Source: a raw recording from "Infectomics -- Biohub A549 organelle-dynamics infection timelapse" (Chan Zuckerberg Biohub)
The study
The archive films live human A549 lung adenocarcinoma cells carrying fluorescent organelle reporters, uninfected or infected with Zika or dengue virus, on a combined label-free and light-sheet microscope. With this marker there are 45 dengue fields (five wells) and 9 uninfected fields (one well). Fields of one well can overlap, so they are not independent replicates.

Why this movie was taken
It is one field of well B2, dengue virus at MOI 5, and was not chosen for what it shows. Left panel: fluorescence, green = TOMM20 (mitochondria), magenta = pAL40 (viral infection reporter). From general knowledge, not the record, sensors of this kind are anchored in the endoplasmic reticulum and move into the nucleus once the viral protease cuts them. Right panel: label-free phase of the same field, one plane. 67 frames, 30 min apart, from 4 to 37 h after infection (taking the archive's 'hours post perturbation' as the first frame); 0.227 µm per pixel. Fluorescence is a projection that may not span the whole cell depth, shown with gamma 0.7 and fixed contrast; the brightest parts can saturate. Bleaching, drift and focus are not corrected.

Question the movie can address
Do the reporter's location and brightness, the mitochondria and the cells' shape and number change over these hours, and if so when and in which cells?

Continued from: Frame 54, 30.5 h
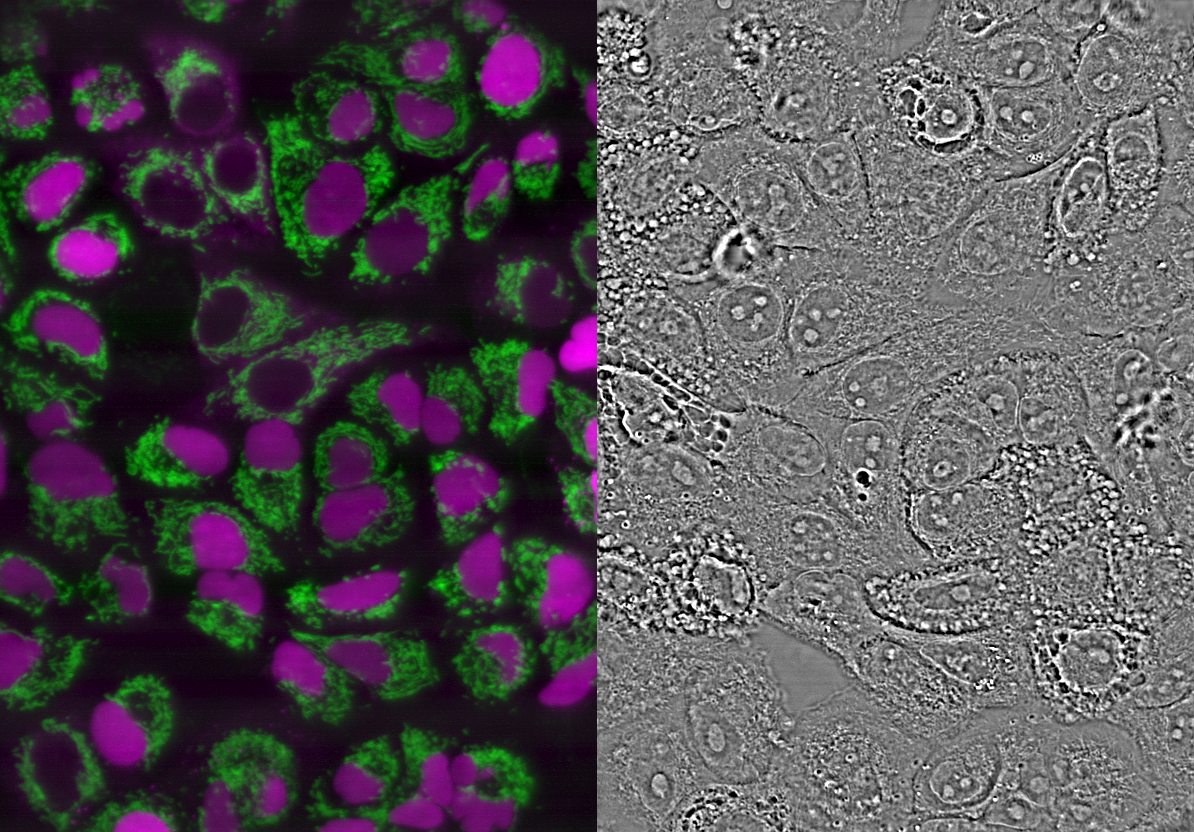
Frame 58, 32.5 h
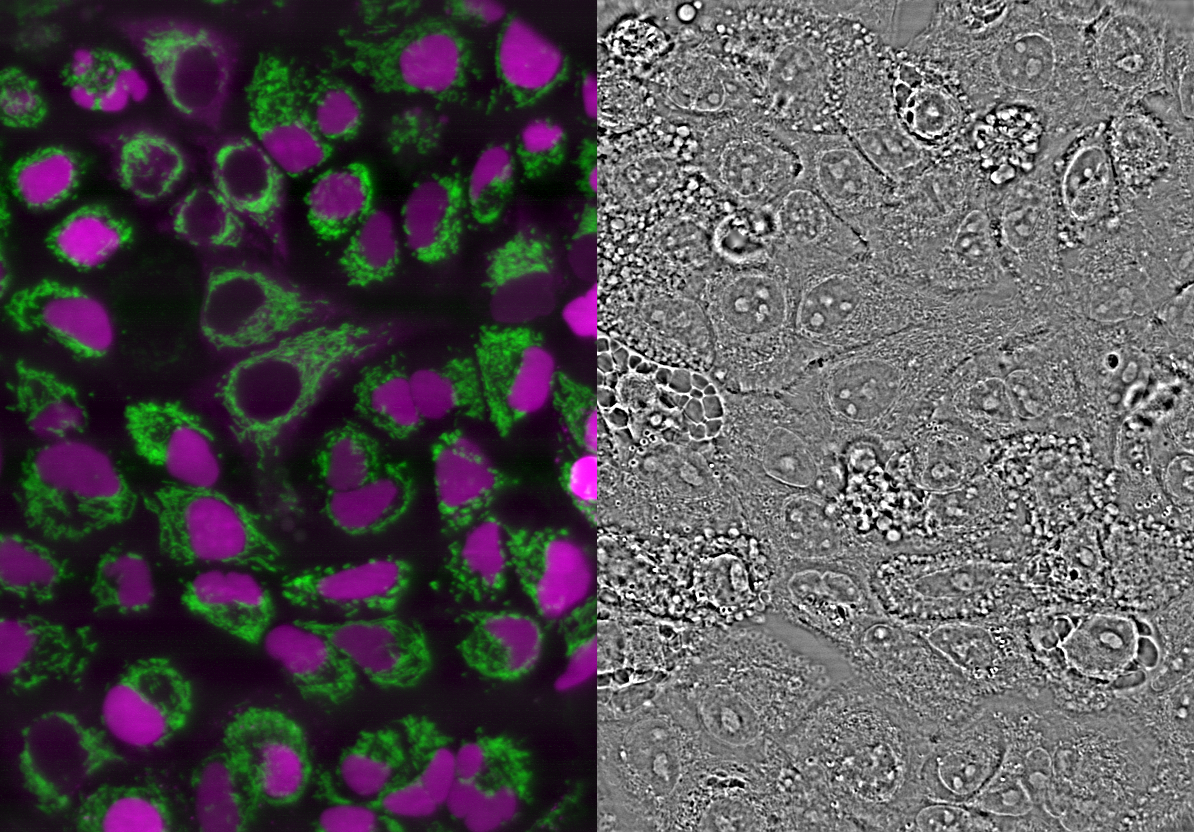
Cell death continues while other cells still divide. A protease-positive cell in the lower centre keeps its filled nucleus at 31 h, then collapses within half an hour into a blebbed, refractile clump. Only a small pAL40 remnant is left at 31.5 h, and then faint TOMM20, so membrane rupture or degradation probably follows an apoptosis-like collapse. An upper-central positive cell does the same between 32 and 32.5 h. Neither was conspicuously vacuolated beforehand.

Meanwhile, two positive upper-central neighbours divide: one rounds at 31 h, the other is in anaphase at 31.5 h, and by 32 h their daughters' nuclei have refilled. The second is the cell whose dark nucleus had gained pAL40 only in the preceding hours. Its daughters' nuclei now hold as much reporter as it did or slightly more, which strengthens the case that late protease activity had released sensor there. A dark-nucleus cell to their left also divides, but its daughters stay dim, again indicating that refilling needs cut sensor.

Vacuoles enlarge into a honeycomb in the left-margin cell and swell around the contracted lower-right cell, though both persist.

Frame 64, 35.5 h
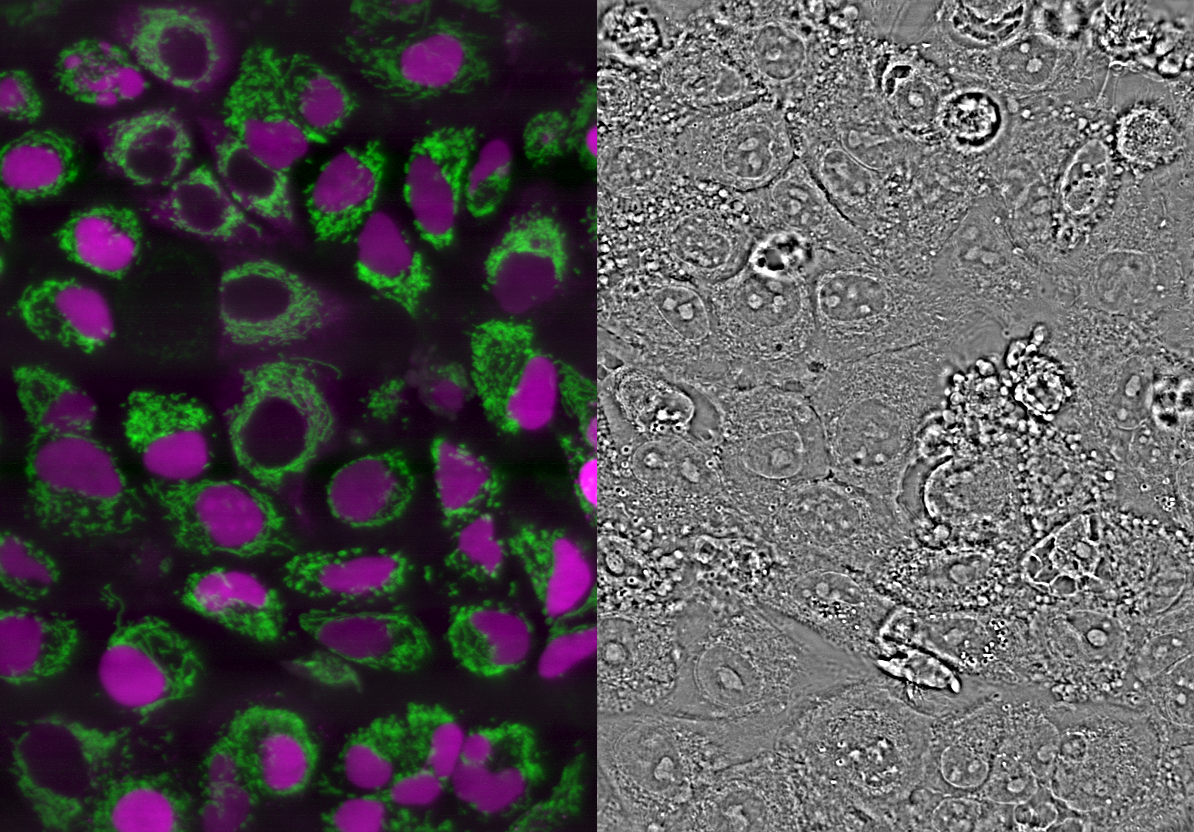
Cell death is accelerating among protease-positive cells. One of two touching positive cells right of centre condenses its pAL40-filled nucleus by 35 h, and by 35.5 h both have collapsed into a blebbed mass with faint TOMM20. Just below, one of another positive pair shrinks at 34 h and disappears by 34.5 h, while its neighbour survives. A lower-central cell is replaced by refractile fragments between 35 and 35.5 h. Rapid nuclear shrinkage and blebbing suggest apoptosis followed by membrane rupture.

The two vacuolated cells followed at 32.5 h instead lose their vacuoles and keep filled nuclei and structured TOMM20, even as another cell becomes honeycombed. Vacuolation is therefore reversible and not a reliable sign of fatal injury.

A positive upper-right cell rounds and loses nuclear reporter by 33.5 h but has not divided two hours later; stalled mitosis or death is possible. The dark-nucleus cells survive with filamentous mitochondria, consistent with virus-linked death. One of them, the right-margin daughter of the dark cell that divided near 30 h, begins a slight nuclear gain in pAL40, perhaps the start of another late release.

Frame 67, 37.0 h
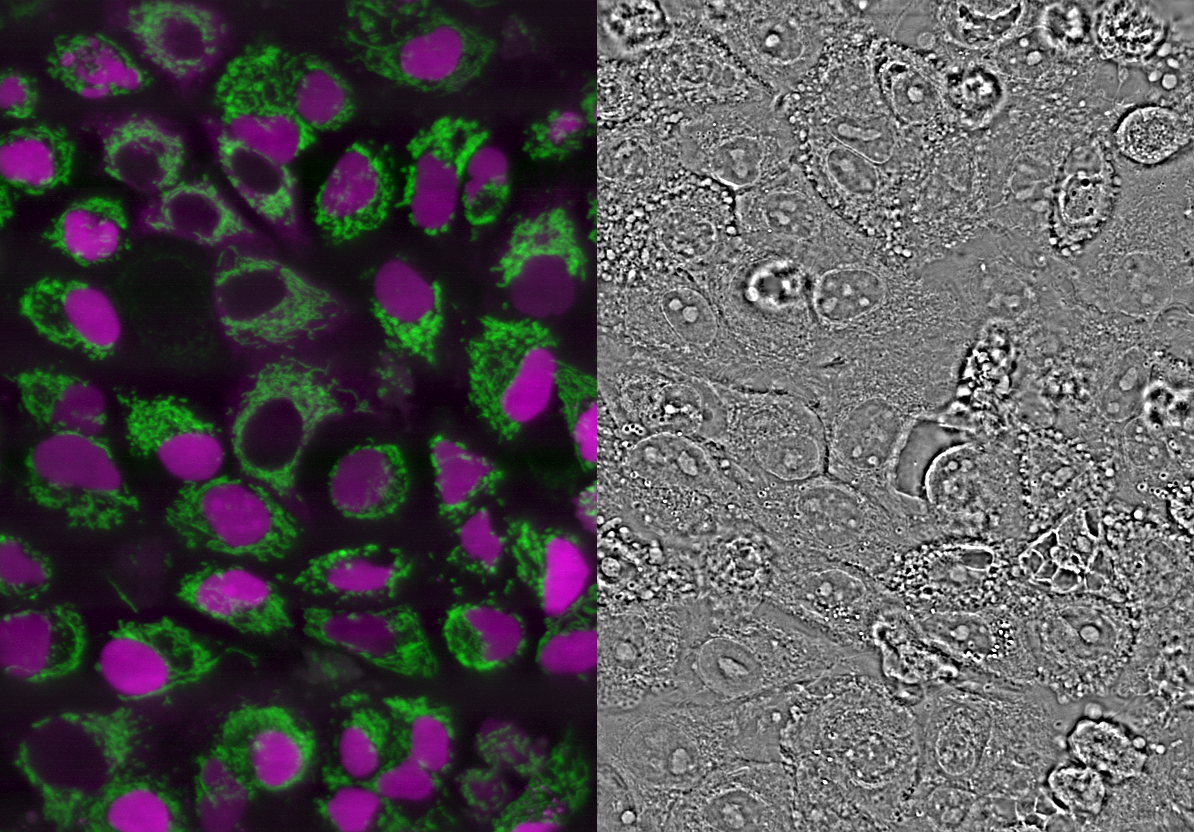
Protease-positive cells are still entering mitosis at the end of the movie, even with abnormal nuclei. The right-hand of the two lobed cells at the lower edge, lobed since their parent's division 24 h earlier, keeps its pAL40-filled lobes at 36 h, then is a full sphere at 36.5 h with its reporter dispersed and TOMM20 in pieces. By 37 h it is knobbly and split into unequal refractile masses that retain TOMM20. This may be irregular, perhaps multipolar division, or death during mitosis; refilling nuclei or later loss of TOMM20 would have decided it.

The upper-right sphere remains undivided about 3.5 h after rounding, far longer than earlier mitoses here, so arrest or damage is likelier. The collapsed pair loses its last pAL40 remnant and most TOMM20, as expected after membranes fail. A very bright right-margin cell also loses reporter by 36.5 h, from mitosis or death. Below the collapsed pair, a positive cell survives beside a widening smooth crescent, probably a vacuole.

The right-margin nucleus that was dark at 30 h has gained about half again in pAL40 by 37 h, so late release may be under way there. Several other dark nuclei stay dark with filamentous TOMM20: 33 h of filming never shows protease activity in them.

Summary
After dengue enters, its RNA is translated at the ER and the NS2B-NS3 protease accumulates. The protease should cut pAL40 from its anchor so that it can enter the nucleus. At 4–5 h, no release was visible. One nucleus began filling between 5 and 7 h, more by 9–10.5 h, and most were filled by 18 h. A related ER-anchored reporter behaved similarly in another line, with onset near 8 h (PMC9640912). A central and upper-central group stayed dark, though one member gained nuclear signal after 26.5 h and a dark cell's right-margin daughter gained a little by 37 h.

Protease-positive cells kept dividing. Their nuclei emptied as the envelope presumably opened, then refilled in the daughters, consistent with re-import of cut sensor. Dark cells that divided near 27, 30 and 32 h gave dark or dim daughters, whereas the late-filling cell's daughters refilled, so nuclear re-formation alone does not explain refilling.

Division and spreading closed most of the open ground. Two cells lacking both markers probably collapsed at 24.5–25.5 h. Positive cells collapsed and blebbed from 27.5 h, more often after 31 h, suggesting apoptosis-like death followed by membrane rupture, while others survived or entered mitosis until 37 h.

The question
The movie answers partly. Reporter relocation is clear, and it is absent as a trend in two uninfected fields: filled-looking nuclei rose here to about 40 but declined there. Dark nuclei persist at 37 h, and brief losses of nuclear signal accompany mitosis. TOMM20 shows no general collapse in living cells. Dark cells keep longer filaments than filled cells at 18–30.5 h. Dengue protease cleaves mitofusins and impairs fusion in A549 cells (PMC4696832), but filaments also shortened with time in the uninfected fields, so thickness, expression, density and bleaching could contribute. Rounding is mostly mitotic early. Rough, refractile texture in phase, from collapse, debris, vacuoles and rounding, grew from about 1% to 8–11% of the field after 31 h, reached 5% in another infected well, and stayed below 3% in the uninfected fields. That links the late damage to infection, but the controls come from one well and are less crowded. Net number was not counted.

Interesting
1. The dark-nucleus cells cluster and their daughters mostly stay dark or dim. They may share ancestry, interferon signalling, poor viral entry or a defective sensor; in the two late converters the sensor probably works. The pattern is firm in this field; its cause is a guess. Lineage tracking, staining for dengue RNA and NS3, and re-challenge with virus would separate these. Staining would also show whether the marker-free cells that collapsed were infected.

2. Mitosis may fail in some infected cells. A lower-edge cell with a smooth, filled nucleus divided at 12–12.5 h into daughters whose nuclei stayed multi-lobed for a day; one split unequally at 37 h. An upper-right cell stayed round for about 3.5 h without dividing, whereas a lower-island cell finished within about an hour at 18.5–19.5 h. Confidence is low: these are single cells, and A549 tumour cells may missegregate without virus. Chromosome and spindle imaging in many infected and uninfected cells would test it.

3. Large vacuoles can resolve without death: two cells lost them by 35.5 h and kept structured TOMM20, while several cells collapsed without conspicuous vacuoles. I am fairly sure of the reversal, not of its cause. Endosome, ER and macropinocytosis markers, with viability dyes, could identify the vacuoles.

